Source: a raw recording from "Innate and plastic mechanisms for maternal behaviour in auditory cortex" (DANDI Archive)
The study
The authors image calcium in excitatory or inhibitory neurons of the auditory cortex of female mice while playing pure tones, recorded pup distress calls, and calls morphed to be faster or slower. They ask how much of the cortex's sensitivity to pup calls is innate, and how experience with pups and oxytocin shape it.

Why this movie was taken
NV103 is a pup-naive virgin female never co-housed with pups, a control for hearing calls under the microscope on three consecutive days; this is day 1. Trains of 4 kHz tones at several repetition rates were played; sound times are not stored, so no change can be matched to a sound. One grey panel shows in vivo two-photon imaging of a calcium indicator (type not recorded) in excitatory neurons; a cell brightens as calcium rises with firing. The clip is raw frames 1159-1392 of 1620, 228 frames over 58.11 s (about 0.26 s apart). A 7-frame (1.8 s) running mean and 1.3 px smoothing blur brief events; the flickering grain is photon noise. Contrast is fixed; motion and bleaching are uncorrected. Scale is not recorded; the view may be rotated or mirrored. The clip was not chosen for its content and may be uneventful.

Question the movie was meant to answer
Do excitatory neurons in this field change in brightness while tone trains of different repetition rates are played, and if so which ones and when?

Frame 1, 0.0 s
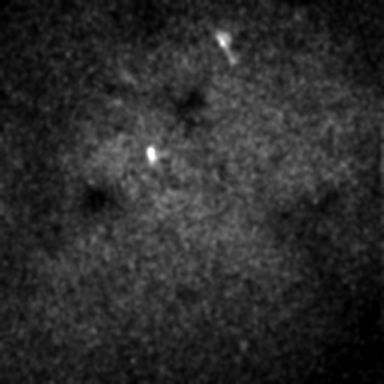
Excitatory neurons of the auditory cortex are being watched in a living virgin mouse. Sound reaches them through the thalamus and neighbouring cortical cells; when they spike, voltage-gated channels admit calcium, which binds the indicator and brightens the cell until pumps and exchangers clear it. In other work, such neurons answer tones sparsely, each tuned to certain frequencies, and many follow slow repetition but adapt to fast trains through synaptic depression and inhibition. Trains of 4 kHz tones at several rates test which cells follow which tempo, a baseline for asking how experience tunes the cortex to the rhythm of pup calls.

At the start most neurons appear to be at low calcium: few somata stand out from the dim, diffuse neuropil, the mesh of labelled dendrites and axons. Dark gaps in it are probably blood vessels or their shadows, which lack indicator. Two structures are already bright. One, near the edge of the field, looks like a soma with a tapering process, probably a dendrite; the other is a small compact body with a faint extension. One frame cannot tell firing from strong expression or calcium overload in an unhealthy cell; a rise and decay would favour firing.

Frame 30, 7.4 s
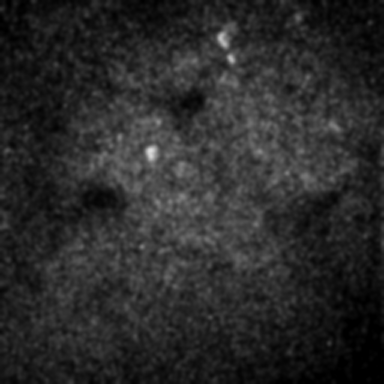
The soma by the field edge probably goes through a burst of firing: it brightens over the first 2 s, holds a plateau to about 4 s, then loses about half its signal by 6 s without leaving its place. Calcium entry followed by clearance would give this course, with the 1.8 s averaging blunting both flanks. Its process dims briefly and reads more as a separate spot, so a small local change in depth may add to the fall.

A faint body between the compact body and the nearest dark gap, possibly a second soma, brightens from about 2 to 5 s and fades with the edge soma, which hints at shared input. The compact body only declines, from a moderate level to its lowest near 6 s, as calcium clearing after earlier firing could do.

The neuropil and the dark gaps, probably vessels, stay in register meanwhile. Tissue moving through the imaging plane should disturb them as well, so movement is the weaker explanation. The neuropil shows no obvious field-wide surge, so any synchronous population response was weak or too brief to survive the averaging.

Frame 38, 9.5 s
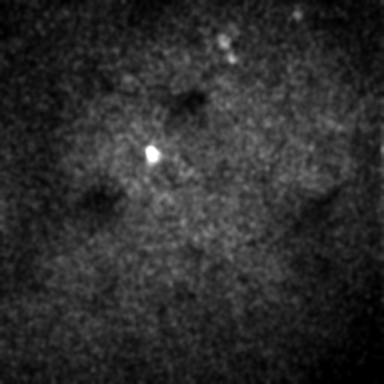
The compact body probably takes in calcium during a burst of firing. It stays near its earlier level until about 8.7 s, then brightens steeply by 9.2 s and has about doubled its signal over its surroundings by 9.5 s, all without leaving its place. Averaging would stretch even a sudden calcium rise over nearly two seconds, so the true onset may be sharper. Its outline fills out as it brightens, which a dim cell body does when its fainter parts rise above the neuropil and its brightest part reaches the limit of the display.

The surrounding neuropil and vessel-like gaps stay in register, so a shift in depth is a weaker explanation, though a very small one cannot be excluded. The soma by the field edge reaches a low point at about the same time, so the two cells are not driven together here. A small rounded body near the corner, possibly another soma, has been brightening gradually since about 5 s. Whether a tone drove either cell stays unknown.

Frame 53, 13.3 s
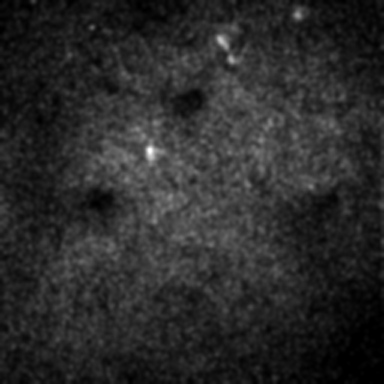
The compact body completes a rise and fall that looks like calcium entering during firing and then being cleared. It is largest and brightest at about 10.2 to 10.8 s, when a thin process, probably a dendrite, runs from its lower side past a dim, ring-like profile, probably a soma with an indicator-free nucleus. Body and process then fade together, mostly between 11.3 and 12.0 s, as calcium shared through one connected cell would, and the body levels off near its earlier signal. The tissue around it keeps its pattern throughout, which movement through the imaging plane would be expected to change.

Other cells are active on their own schedules. A structure cut by another field edge, possibly a soma, brightens modestly and fades with the compact body. The soma by the nearer edge doubles its signal between 9 and 12 s, later than the compact body. The small corner soma dips near 11.5 s and then brightens strongly by 13.3 s. The neuropil shows no surge to match, so this is scattered activity rather than a synchronous response.

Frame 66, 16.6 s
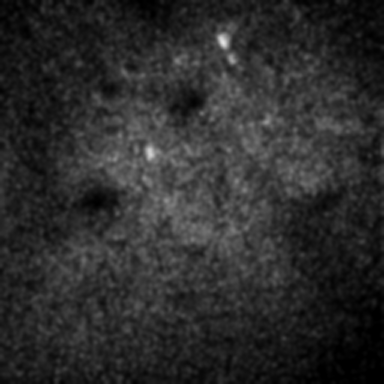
The small soma near the corner probably ends a burst of firing. It holds its brightest level from about 13.3 to 14.5 s, then fades most of the way into the background by 15.6 s while staying in place, as calcium clearance would make it do. Resting cells are barely visible here, so such a cell can appear and vanish without the tissue moving.

The soma by the field edge recovers as the corner soma fades, rising from a low near 13.5 s to a steady middle level by about 15.4 s. Its process looks joined at about 13.8 to 14.3 s and more like a separate spot by 15.6 s, but keeps similar signal, so part of this may be a small local change in focus or noise in the faint link between them.

The compact body is at its low point near 15 s and regains only a little by 16.6 s. Another small body on the far side of the vessel-like gap, possibly a soma, begins to brighten from about 15 s. The neuropil shows no strong shared surge, so there is no clear sign of a synchronous response.

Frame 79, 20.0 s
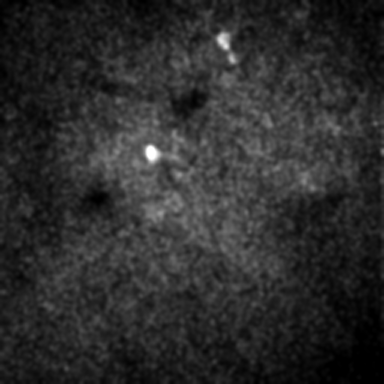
The compact body brightens for a second time, most likely because calcium is entering it again during firing. It stays dim and narrow through 18.4 s, gains slightly by 19.2 s, then more than doubles its signal over the surroundings by 20.0 s without leaving its place. A faint side process, probably a neurite, becomes clearer beside it from about 18.9 s, as calcium spreading into connected branches could make it, although one bright neighbour passing nearby would look similar.

The activity is not confined to this cell. A faint rounded patch farther below it, possibly a soma, emerges over the same second, and the neuropil in the middle of the field starts to gain a little. The soma by the field edge holds its middle level and is only just beginning to rise by 20.0 s. The vessel-like gaps stay in place and the field does not shift detectably, so movement is less likely to explain these gains than neurons becoming active close together in time.

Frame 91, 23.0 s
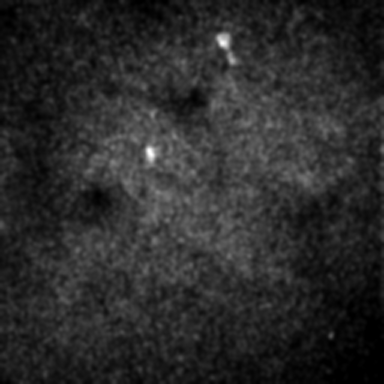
Several neurons are active within about two seconds of each other, the nearest thing yet to a shared response. The compact body stays large and bright from 20.5 to 21.5 s, then fades steeply by 22.3 s. The faint patch below it, possibly a soma, peaks near 20.8 s and is gone by about 22.5 s. The small soma beyond the vessel-like gap and the soma by the field edge both peak near 21.5 s, and the faint body beside the compact body peaks near 22 s. The central neuropil rises by about 5% around 21 s and falls back, as added activity in many fine axons and dendrites would make it.

The field does not shift detectably, and the vessel-like gaps keep their places, so overlapping firing explains this better than the plane moving. One caution is the edge soma's process, which becomes a thin, continuous line around 21.0 to 21.5 s with less signal in its spot; a slight change in depth may be superimposed there.

The compact body's two peaks are about 10.5 s apart, which could reflect repeated sound or spontaneous bursts; two episodes cannot decide.

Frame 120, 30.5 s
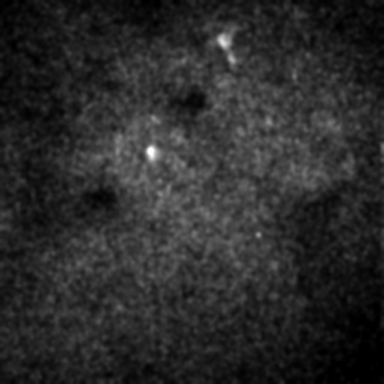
The field settles to mostly low calcium for several seconds, then the soma by the field edge starts to load calcium again. That soma falls to a low near 26 s, stays faint to about 28.7 s, and climbs steadily to 30.5 s. The faint body beside the compact body is also at its lowest near 24 s and slowly recovers, so the two cells continue to rise and fall roughly together. Shared input would do this, and the stable pattern of the surrounding tissue makes movement a weaker cause.

The small corner soma has a brief, weaker second episode at about 24.3 to 25.6 s, roughly doubling over its previous level and then fading, as a short burst of firing would produce.

The compact body keeps its place near its low level, with small fluctuations. It is only modestly fuller by 30.5 s, which could be the start of a third rise about 10 s after the last, but is too small to count yet. The neuropil shows no surge, so nothing suggests a population response to the tones here.

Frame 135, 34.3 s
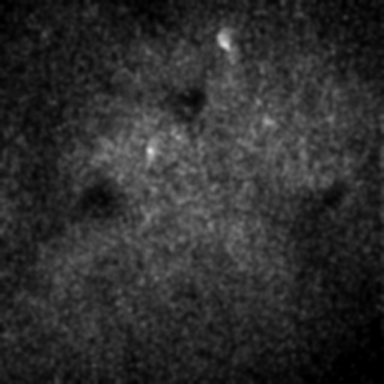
The compact body has a third, much weaker episode, probably a smaller calcium rise, while its neighbours respond more strongly. It peaks near 31.2 s, about 10 s after the second peak but with only about half the gain, and is back to its low level by about 33 s. The recurring interval makes a repeating cause more plausible, though one weak peak is thin evidence.

The soma by the field edge rises to a bright plateau from about 31.7 to 33.5 s, then falls by 34.3 s. It rounds up as it brightens, which a cell nearing the limit of the display would do without changing shape. The faint body beside the compact body peaks with it, near 32 s, and the small soma beyond the vessel-like gap follows near 33.5 s. The edge soma's peak again trails the compact body's by one to two seconds, so the two are staggered rather than opposed.

The field holds its position until about 34 s and the neuropil changes little, so these look like individual bursts close in time, without a strong population surge. Around 34.3 s the tissue starts to shift, which may explain the thin extensions now flanking the compact body.

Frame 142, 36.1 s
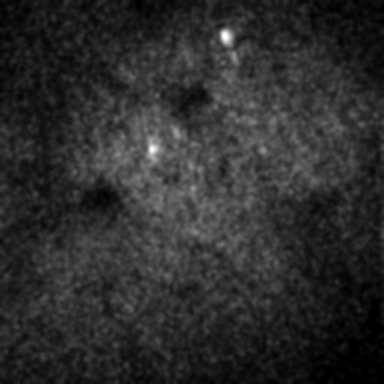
The tissue now moves, and this movement rather than calcium explains most of what changes. From about 34.3 s the neurons and vessel-like gaps are displaced together by nearly 1% of the field width, furthest at about 35 to 36 s, and the pattern of surrounding cells matches its usual form least well near 35.3 s, so some change of depth probably accompanies the sideways shift. The mouse probably made a body movement. In other awake mice, depth shifts of a few microns make small structures look brighter or dimmer [PMC7318612].

The soma by the field edge and the compact body both look dim and drawn out through 34.8 to 35.3 s because averaging smears them along the path, then round up and brighten by 36.1 s as the tissue slows. The neuropil rises by about 6% across most of the field, and the vessel-like gaps grow less dark with it. That could be movement or a change in depth, and an arousal-linked rise in firing could add to it, but these frames cannot separate them. Any firing in single cells is uninterpretable here.

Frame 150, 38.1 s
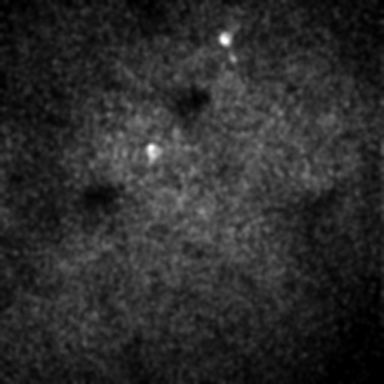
The tissue comes to rest slightly displaced and begins drifting back, while the bright cells return to separate courses. Both bright structures and the dark gap between them, probably a vessel, sit shifted in the same direction, which confirms that the tissue itself moved. The surrounding pattern is recognisable again, and the neuropil has returned to its usual level by about 37 s.

The compact body regains a moderate level by about 36.9 s and then holds it to 38.1 s, with a side bulge and a tapered lower end. Much of this is its outline sharpening after the movement, although some calcium entry could contribute. The soma by the field edge peaks near 36.9 s and dims by 38.1 s. The short fragment beside the compact body, the faint body that has fluctuated with the edge soma before, is brightest near 36.5 s and fades with it. Their joint rise and fall could be shared firing, but it follows the movement too closely to count as clear evidence.

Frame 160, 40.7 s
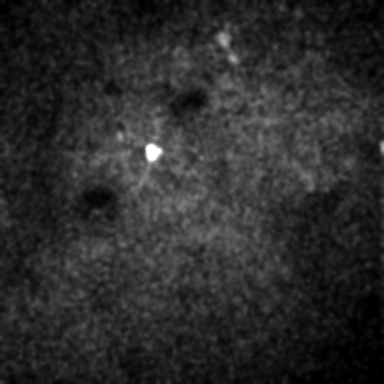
The compact body rises toward its brightest level so far, most likely during a strong burst of firing. It narrows slightly through 39.4 s, then brightens by 39.9 s and has gained about three quarters over its earlier moderate level by 40.7 s, while the tissue, nearly back in position, drifts very little. A faint process above it becomes clearer from 39.4 s, and a thin one runs from its lower side by 40.7 s, much as at the first peak. These radiating processes suggest the body is a small pyramidal-like soma with dendrites, which become visible as spikes carry calcium into them.

A structure cut by another field edge, possibly a soma, brightens in place from about 39.9 s, in step with the compact body as it did at the first peak. That pairing hints at shared drive. The soma by the field edge meanwhile dims to a low near 40 s, so it does not join the rise. The neuropil shows no surge, and the other cells stay quiet, so this is local activity rather than a population response.

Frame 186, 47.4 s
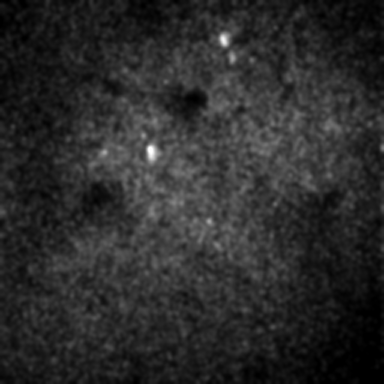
The compact body passes its fourth episode and its signal clears as expected for one connected neuron after firing. It is largest at about 41.5 to 42.2 s, with its lower process, probably a dendrite, still visible. The process is lost by 43.0 s and the body is near its low level by 45 s. The structure at the other field edge peaks at about 41.3 s and fades by 43.5 s, alongside it.

The soma by the field edge follows: it rises from about 41 s to a peak near 43 s and stays bright to 46 s, and the faint body beside the compact body brightens over the same period. This order, edge soma after compact body by one to two seconds, was also seen near 21 and 32 s, so it may reflect a shared cause reaching the cells differently.

The compact body's peaks near 10, 21, 31 and 41.5 s are about 10.4 s apart, though the third was weak. Regularly spaced tone trains could set that pace. Vasomotion cycles near 0.1 Hz in mouse cortex [PMC12361817], but the vessel-like gaps show no matching cycle here and the tissue barely moves. The neuropil stays without a strong surge.

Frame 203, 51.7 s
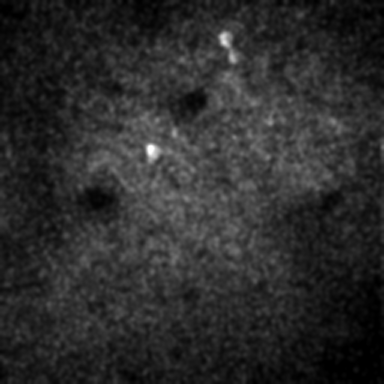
The compact body is rising for a fifth time, close to when the roughly 10 s spacing predicted, and calcium entering during firing again fits best. After a small bump near 47 s it drifts down to a low near 50 s, develops a side bulge from about 50.2 s, then becomes broader and brighter by 51.7 s, in place. The gain is still modest and no peak has passed yet. The bulge lies where the rest of its soma fills in during bright phases.

The dark gaps, probably vessels, and the ring-like profiles nearby, probably somata with indicator-free nuclei, keep their usual arrangement, and the tissue shifts very little. Single faint fragments come and go near the limit of the noise and say little about depth.

The soma by the field edge declines to its low point near 50.4 s and starts to recover by 51.7 s, slightly behind the compact body. The neuropil shows no surge.

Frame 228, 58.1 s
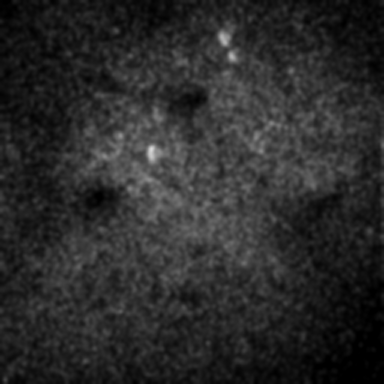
The compact body completes a fifth episode, most likely another burst of firing followed by calcium clearance. It is brightest around 52.7 to 53.8 s, about 12 s after the fourth peak, then fades over several seconds to a dim remnant by 58.1 s. The spacing of its five episodes is therefore about 10 to 12 s, regular enough to suggest a repeating cause but too few, and in one case too weak, to prove one.

Other cells join in a staggered order. The small soma beyond the vessel-like gap brightens at about 52 to 53 s. The soma by the field edge climbs from 51 s, is brightest from about 54.5 to 56 s and falls steeply after that, while its process keeps its signal. The faint body beside the compact body shows two gains, near 52.6 and 55.5 s, and fades with the edge soma.

The field stays in register, so overlapping firing in several cells is the simplest reading, although a small depth change cannot be excluded. The neuropil rises only slightly and slowly, so no strong synchronous response appears, and without sound times nothing can be tied to a tone.

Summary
Sound-driven or spontaneous spikes admit calcium through voltage-gated channels, and the indicator brightens each excitatory neuron until pumps and exchangers clear it. Over 58 s most cells stay near the dim neuropil, consistent with low or sparse firing, while a handful rise and fall in place.

The compact body, probably a small soma, brightens near 10, 21, 31 (weakly), 41.5 and 53.5 s, with its lower dendrite visible at the strongest peaks. The soma by the field edge has plateaus near 3, 21.5, 33, 43 and 55 s, and a faint neighbour of the compact body tends to rise and fall with it. Small somata near the corner, beyond the vessel-like gap and at another field edge have single or few episodes. Around 20 to 22 s several cells overlap and the central neuropil gains about 5%.

The tissue visibly moves only once, at about 34 to 36 s, by nearly 1% of the field width. Otherwise the surrounding cells and vessel-like gaps hold their pattern whether the compact body is bright or dim. Firing therefore explains its episodes better than movement, although a small depth shift cannot be excluded.

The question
Yes, some neurons change. The compact body is dim at 16.6 s, bright and broad at 40.7 s and dim again at 58.1 s, at least doubling its signal over its surroundings at its strongest peaks. The field-edge soma varies about threefold. Briefer changes occur in the corner soma (about 13 to 14.5 s), the soma beyond the gap (near 21.5 and 33.5 s) and the structure at the other field edge (41 s). The brightening at 34 to 36 s coincides with movement and should not be read as a response. Without sound times, no change can be assigned to a tone or repetition rate, so the movie does not demonstrate tone responses or tempo preference. Nor does it show that they are absent, since averaging and noise could hide brief or weak ones.

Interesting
1. The compact body's episodes are 10 to 12 s apart. Recurring tone trains or spontaneous bursting could set this pace. Vasomotion runs near this rate in mouse cortex [PMC12361817], but the vessel-like gaps show no matching cycle. In another recording of this same field, with morphed pup calls, the compact body stayed nearly constant and real tissue shifts only dimmed it by about a fifth. I am fairly confident that it fires here, and unsure what paces it. Sound times and a recording in silence would separate the options.

2. The field-edge soma usually peaks one to two seconds after the compact body, and rises and falls with the faint body beside the compact body, which also happens in the other recording of this field. Shared synaptic input could link them, as could arousal. My confidence in the pairing is moderate and in the lag low. Longer recordings with sound times and pupil or running measurements would test both.

3. The field-edge soma and the compact body stay visible between episodes, unlike most cells. This could reflect strong expression, sustained firing, or calcium overload in an unhealthy cell. Their repeated falls and rises argue against fixed overload. Checking for nuclear indicator filling, following the cells over days, and cell-attached recording would distinguish these.

